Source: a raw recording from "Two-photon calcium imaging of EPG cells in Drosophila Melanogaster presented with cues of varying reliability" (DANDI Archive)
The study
The authors image EPG (head-direction, or compass) neurons in head-fixed Drosophila walking on an air-supported ball, with a stripe and/or wind as direction cues, to ask how cue reliability shapes the head-direction signal and how cues are combined and learned.

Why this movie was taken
It belongs to the trials in which a bright stripe rotates around the fly in open loop, independent of her turns; its speed, direction and position are not in the file. Adult female, 60D05/GCaMP7f; GCaMP7f brightens with calcium, a proxy for activity. The protocerebral bridge runs across the frame; each half maps the full circle of directions. Top: fluorescence, mean of 12 planes (no depth information). Bottom: same view, rise above each pixel's 20th percentile in the clip; leftover brain movement also shows there. 138 frames, 0 to 29.88 s, about 0.22 s apart, two volumes averaged per frame; rigid in-plane motion correction, smoothed, fixed contrast, no bleaching correction stated. Scale not recorded; view rotated, possibly mirrored. Heading on the ball (cumulative degrees): 0 at 0 s, -25 at 1 s, about 0 to 2 from 3 to 8 s, 32 at 9 s, -90 at 12 s, -152 at 20 s, -293 at 27 s.

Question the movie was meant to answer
Where in the bridge is EPG activity over time while the stripe rotates, and does it relate to the fly's own turning?

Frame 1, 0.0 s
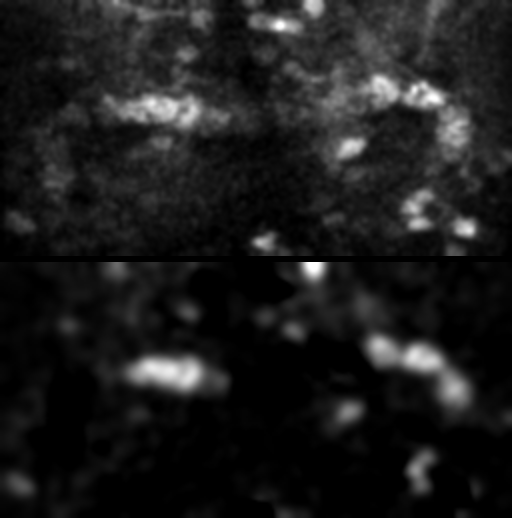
EPG neurons are the fly's compass cells. From other work, each takes input in one wedge of the ring-shaped ellipsoid body and sends its axon to one glomerulus of the protocerebral bridge. Mutual excitation and broad inhibition, partly through Delta7 neurons in the bridge, keep one group of neighbouring wedges active. Because both bridge halves map the full circle, that single bump appears as two. PEN neurons shift it when the fly turns, while visual and wind-sensitive ring neurons can anchor it to outside cues. Here the stripe rotates regardless of her turning, so vision and self-motion can disagree, and the bump's path may show which carries more weight.

The compass already holds a definite direction. GCaMP7f is high in a stretch of glomeruli in the middle to inner part of one half, and in about three glomeruli from the middle toward the outer arm of the other, while the rest of the bridge is dim. This offset fits two copies running in the same order across the bridge rather than mirrored. Compact bright spots off the arch are probably cell bodies or other neurites, not bridge activity. One frame cannot say whether stripe or turning set this position.

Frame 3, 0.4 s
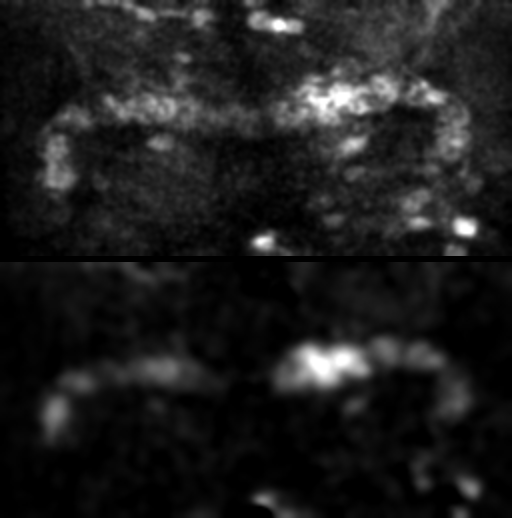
The EPG bump shifts its direction estimate quickly, and both bridge copies move the same way across the structure. In one half, GCaMP7f spreads from the middle and outer glomeruli toward the midline by 0.2 s, then peaks in the inner glomeruli by 0.4 s as the outer ones dim. In the other half the middle-inner stretch fades while the outer arm brightens from its inner part toward its tip, supporting the same-order layout. Neighbouring glomeruli light in sequence in both halves, which favours a sweep over a jump. The faint old positions are probably calcium still clearing, so the network may already have moved further.

By 0.4 s the mean direction has moved about 105°, a little over two glomeruli at the known 45° each, and the lingering calcium makes that a minimum. The ball records only -25° over the first second, so turning alone seems too small unless she turned and came back between those readings. The stripe may be pulling the bump through ring-neuron input, but its position is unknown.

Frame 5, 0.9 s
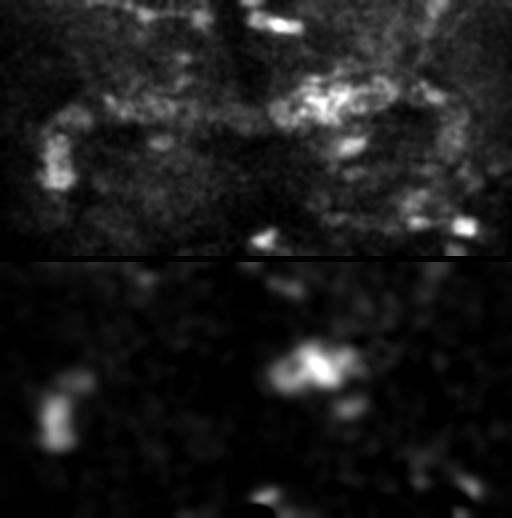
The compass pauses at its new direction, and the fast shift gives way to a much slower drift. The old positions lose nearly all their excess GCaMP7f by 0.7 s, both in the outer glomeruli of one half and the middle-inner stretch of the other. This supports the earlier reading that they were calcium left over from a bump that had already moved. Broad inhibition, probably including Delta7, would keep those EPG neurons quiet while mutual excitation sustains the new group.

Within that group, activity still edges the same way in both copies: the innermost glomeruli of one half gain while their outer neighbour weakens, and the signal in the other half's outer arm extends toward its tip. From 0.7 to 0.9 s this creep is only about 10°, so her -25° turn by 1 s could account for it, but not for the whole shift of about 145° since 0 s. A visual pull followed by slow tracking of either cue remains possible.

A spot beneath the active inner glomeruli is bright too, but it was as bright at 0.0 s while they were dark, so brain movement explains it better than a neurite of these cells.

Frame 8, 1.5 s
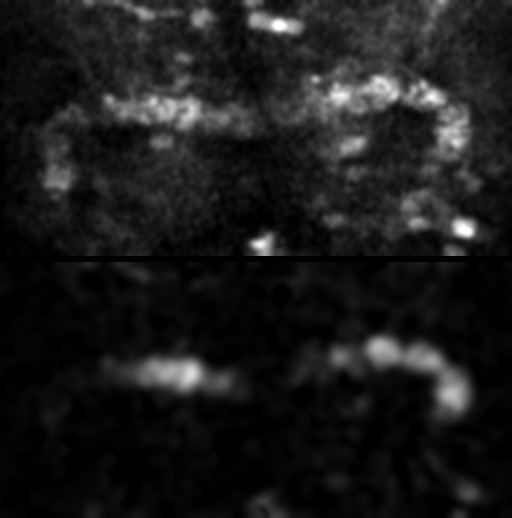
The compass leaves its pause, and by 1.5 s its bump is back close to the direction it held at 0 s. In one half, GCaMP7f passes from the inner glomeruli to the middle and outer arm; in the other it leaves the outer arm for the middle-inner stretch. Both copies again move together, by about 150°.

The route is uncertain. At 1.3 s most of the bridge glows weakly, as if the bump were briefly spread over the circle, with calcium decay blurring the change. In one half the glomerulus next to the old site lights early, as in backtracking. Yet at 1.5 s its outer arm is already as bright as that neighbour while the glomerulus between them lags, and in the other half the glomeruli by the midline light before those farther out. This is what a bump leaving the inner end and wrapping round to the outer tip would give, so a wrap or a jump fits at least as well as a reversal. A steadily circling stripe would produce a wrap.

Her heading goes only from -25° at 1 s to -13° at 2 s, far too little to carry the bump through PEN neurons unless she turned further between readings.

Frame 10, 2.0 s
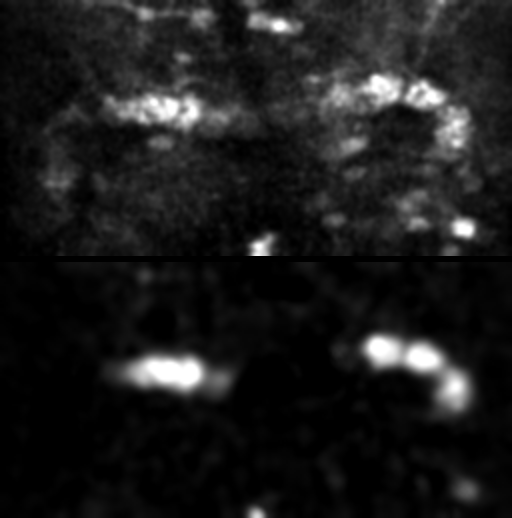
The compass is briefly near the direction it held at 0 s, and its signal grows stronger and sharper there. GCaMP7f climbs from 1.5 to 2.0 s in the same glomeruli of both halves, while the inner glomeruli of one half and the outer arm tip of the other lose their leftover signal. Part of the rise is probably calcium building up in EPG neurons whose turn to fire has just come. Mutual excitation and broad inhibition would also sharpen the bump as the old site falls silent. In other work, bump amplitude grows with turning speed (PMC9729112), but that cannot be tested here.

Position changes by less than one glomerulus. The peak in one half moves from the outer arm toward the two middle glomeruli, and in the other it spreads slightly outward from its inner edge. Both copies therefore creep the same way as in the sweep at 0.2 to 0.4 s. This weakens a simple reversal at 1.3 s and fits a bump that has gone round the circle and is starting another pass, as a circling stripe would cause. Correction of a small overshoot, or slow tracking of her turning, remains possible.

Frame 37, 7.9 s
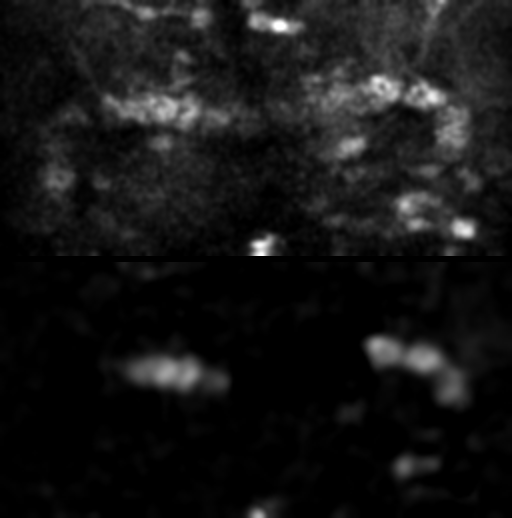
The compass circles while the ball records almost no turning. The EPG bump makes about three laps between 2.0 and 7.9 s, reaching the inner glomeruli of one half and the outer arm of the other at about 2.1, 4.1 and 6.1 s and returning each time to the 2.0 s position. That is one lap per 2 s, or about 180° per second. With heading at 0 to 2° from 3 to 8 s, PEN turning signals are an unlikely driver, so a circling stripe, acting through ring neurons, probably is.

The direction is informative. Each inward passage is an ordered sweep. On the last return, at 7.0 to 7.2 s, the first half relights at its outer arm before its middle, and the other half near the midline first, so the bump left the inner end and wrapped round the circle. At 5.2 s both ends glow weakly together, so a jump there remains possible.

The bump also dims: successive inner visits fall by over 40% from 2.6 to 6.5 s. Bright spots off the bridge change far less, so bleaching or lost focus is unlikely to be the main cause. Her having stopped turning may be.

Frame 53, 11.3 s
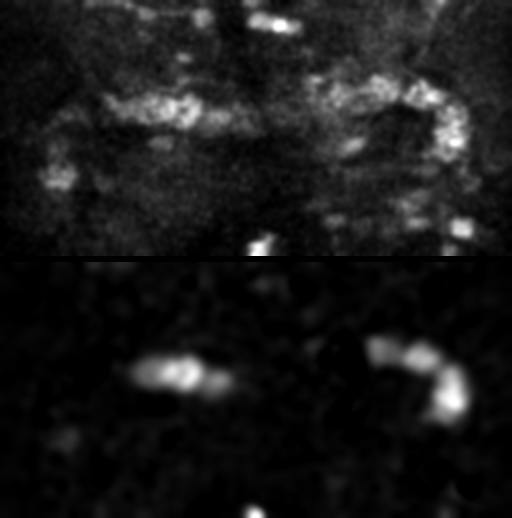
The EPG bump travels about twice round the compass in one direction, and its strength returns. The first lap is dim, with the inner glomeruli of one half active from about 8.1 to 9.2 s. In the second, GCaMP7f shifts from the outer arm to the middle glomeruli by 9.8 s, floods the inner ones by 10.0 to 10.5 s and stays there until 10.9 s. At 11.1 s the outer tip relights before the middle, and the other half first lights beside the midline, so the bump wraps rather than backtracks.

She now turns too: heading goes from 1° at 8 s to 32° at 9 s and -22° at 11 s. That is under 90° of turning in both directions, against about 700° of bump travel. PEN input may add a little, while the stripe probably supplies most of the movement. The pauses at the inner glomeruli suggest the bump does not follow at uniform speed.

The bump ends brighter than at 7.9 s, so bleaching cannot be the main cause of the earlier dimming. Brightness recovers by 9.8 s, soon after she starts turning, so stronger drive during movement is plausible.

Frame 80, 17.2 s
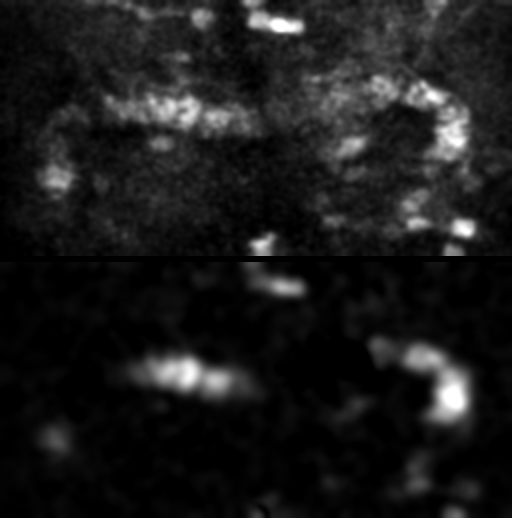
The EPG compass completes three laps between 11.3 and 17.2 s, about 2 s each, and the one-way wrap is now well supported. In the last lap, from 15.5 to 15.9 s, GCaMP7f sweeps from the outer arm of one half through the middle glomeruli to the inner ones, then lingers there until 16.6 s. At 16.8 s the outer tip relights before its neighbours while the middle stays dark, as expected from wrapping rather than backtracking. The other half agrees: activity runs to its outer tip, then reappears near the midline and in the middle. The returns near 13.1 and 15.0 s follow the same order.

That is about 1080° of bump travel, whereas cumulative heading changes only about -100° from 11 to 17 s. PEN turning signals therefore cannot readily explain it; the stripe, through ring neurons, probably does. Her changed heading also leaves the rhythm intact. The pauses at the inner glomeruli may reflect uneven visual drive or a favoured network state.

The spot beneath the inner glomeruli keeps the same excess as they light and fall silent, so it is probably not a neurite of those cells; brain movement is plausible.

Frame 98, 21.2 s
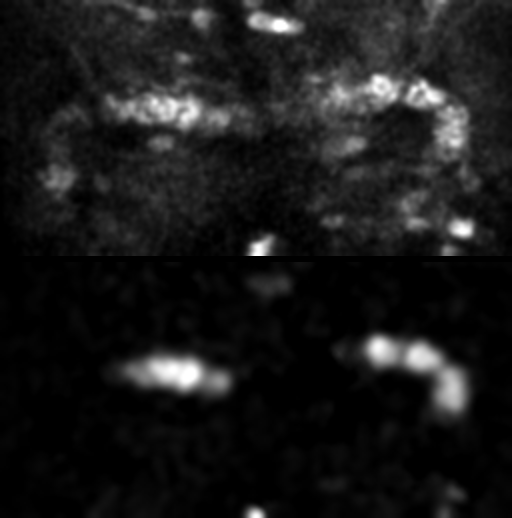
The compass keeps circling, making two laps between 17.2 and 21.2 s. The inner glomeruli of one half and the outer tip of the other are active from about 17.7 to 18.9 s and again from 19.7 to 20.8 s, alternating with the outer arm and middle of the first half. The 2 s rhythm is unchanged.

The inward legs are ordered sweeps, but the returns are less clear than the wrap at 16.8 s. Near 19.0 s the outer tip and the glomeruli beside the midline lead, as in a wrap. At 20.7 to 20.9 s the middle glomeruli of the first half relight at least as early as its outer arm, as in backtracking, yet in the other half the midline glomeruli light first, from 20.5 s. Activity thus rises at both edges of the old bump while the whole bridge glows weakly. The bump may partly dissolve and re-form across the gap; calcium decay and frame averaging would blur a fast wrap in the same way.

Her heading changes only about -45° from 17 to 21 s, so turning does not drive the laps.

The spot beneath the inner glomeruli shows no excess from 19.8 to 20.7 s while they are active, further evidence against a neurite.

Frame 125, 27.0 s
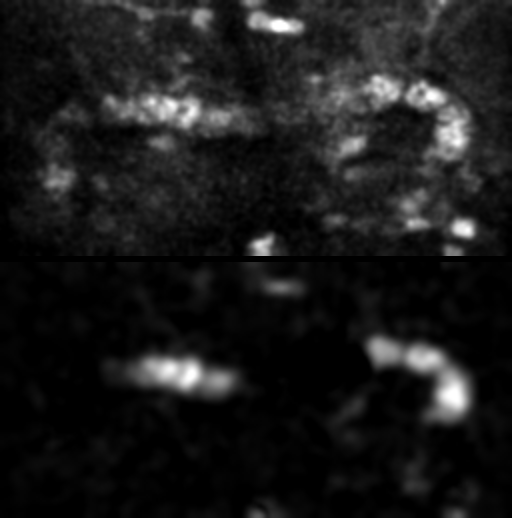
The compass makes three more laps and ends less than one glomerulus from its 21.2 s direction. The bump enters the inner glomeruli of one half at about 21.6, 23.6 and 25.5 s, each time through the middle glomeruli in order. In the last lap it passes from the outer arm to the middle at 25.1 to 25.3 s and sits in the inner glomeruli from 25.7 to 26.4 s. At 26.6 s much of the bridge glows weakly, so the return could be a jump. Yet the outer arm then recovers before the middle, and the other half's signal first leans toward the midline, both favouring a wrap. The return near 24.9 s shows the same order, while that near 22.8 s lights both edges together, as at 20.9 s.

Laps therefore still come every 1.9 to 2.0 s. Such regularity suggests a steadily circling stripe acting through ring neurons, rather than spontaneous switching between favoured states. Her heading changes about -127° from 21 to 27 s while the bump travels about 1080°, so turning does not set its position.

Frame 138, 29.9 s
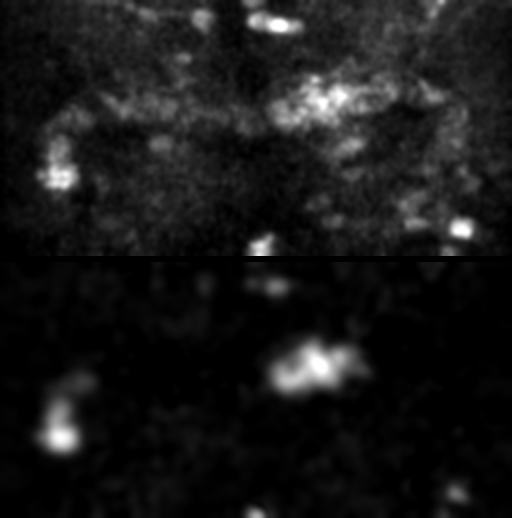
The EPG bump keeps its pace, making about one and a half laps from 27.0 s and ending at 29.9 s almost where it was at 27.9 s, one full lap earlier. It reaches the inner glomeruli of one half and the outer tip of the other at about 27.4 s. At 28.4 s it broadens at both edges, and at 28.6 s much of the bridge glows weakly. The first half's outer arm then leads at 28.8 s, its middle peaks at 29.2 s and its inner glomeruli from about 29.7 s. The other copy matches, relighting first beside the midline, so a wrap is likely, though a jump across the weak stage remains possible.

The inner visits at 27.4 and 29.3 s continue the 2 s rhythm. A stripe circling at that pace, acting through ring neurons, would fit. Turning alone would need about 185° per second; no heading is given after 27 s, but earlier averages were far slower.

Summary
EPG neurons form a ring attractor: from other work, mutual excitation and broad inhibition hold one bump of activity, PEN neurons move it as the fly turns (PMC5440168), and ring neurons tie it to visual cues. The bump reaches the bridge twice because neighbouring wedges project to opposite halves (PMC9477501). In this movie both copies circle almost continuously in one direction. The inner glomeruli of one half light 16 times from 0.2 to 29.3 s, 1.94 s apart on average (range 1.8 to 2.1 s), or about 185° per second.

Each inward passage is an ordered sweep. On most returns the outer tip of that half, and the midline glomeruli of the other, relight before the middle, so the bump wraps round the circle; this is clearest from 11 to 17 s. At about 1.3, 5.2, 20.9 and 22.8 s both edges rise together and the route is unresolved. The bump dims from about 4 s, is weakest from 6 to 9 s and recovers by 9.8 s.

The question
Largely answered for position, less so for cause. EPG activity moves through both halves in the same order, with the inner glomeruli of one half active together with the outer tip of the other (29.9 s), alternating with the positions at 0.0, 7.9 and 21.2 s. Its timing bears little relation to her turning. From 9 to 12 s she turned about 122°, which, if added to the bump's motion, should have shifted pulse timing by roughly 0.65 s; from 9.9 s on, onsets stay within 0.05 s of a fixed rhythm. Over 27 s, heading explains about 13% (±7%) of what full addition would give. A circling stripe acting through ring neurons is the best explanation. Other recordings support it: the same fly in another rotating-stripe trial laps about every 3.9 s, a second fly (64) laps every 1.9 s while turning differently, and a fly with only closed-loop wind shows no such rhythm. In fly 66 the bump made no regular full laps, so following is not universal. Stripe position is still needed as proof.

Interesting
1. The bump keeps its rhythm while its amplitude falls. Pulses are dimmest around 6 to 9 s, after her heading has stopped changing, and brighten as turning resumes; bright spots off the bridge change far less. The same fly's other trial also begins still and dim, then brightens as she starts to turn. Movement or arousal may set EPG gain separately from the visual position signal; bump amplitude correlates with rotational speed in other work, partly through dopamine (PMC9729112). Moderate confidence: two episodes in one fly, and flies 66 and 44 had bright bumps in some still stretches. Compare amplitude with forward and turning speed over many trials.

2. The bump moves unevenly, lingering in the inner glomeruli (15.9 to 16.6 s, 25.7 to 26.4 s). About 44% of frames fall in one 45° stretch of the compass, and the same stretch is favoured in the fly's slower trial. Ring-neuron input may be stronger at some stripe positions, or the network may favour some directions. Low to moderate confidence, since calcium decay and uneven glomerulus spacing can mimic pauses; vary stripe speed and direction with its position logged.

3. Much of the bridge glows weakly as the bump changes position, for example at 3.3, 5.2, 26.6 and 28.6 s. It may partly dissolve and re-form rather than slide, perhaps when the stripe is poorly visible, such as behind her. Low confidence, because frame averaging could blend positions and the bump slides more smoothly in the slower trial; use faster ellipsoid body imaging or a voltage indicator.

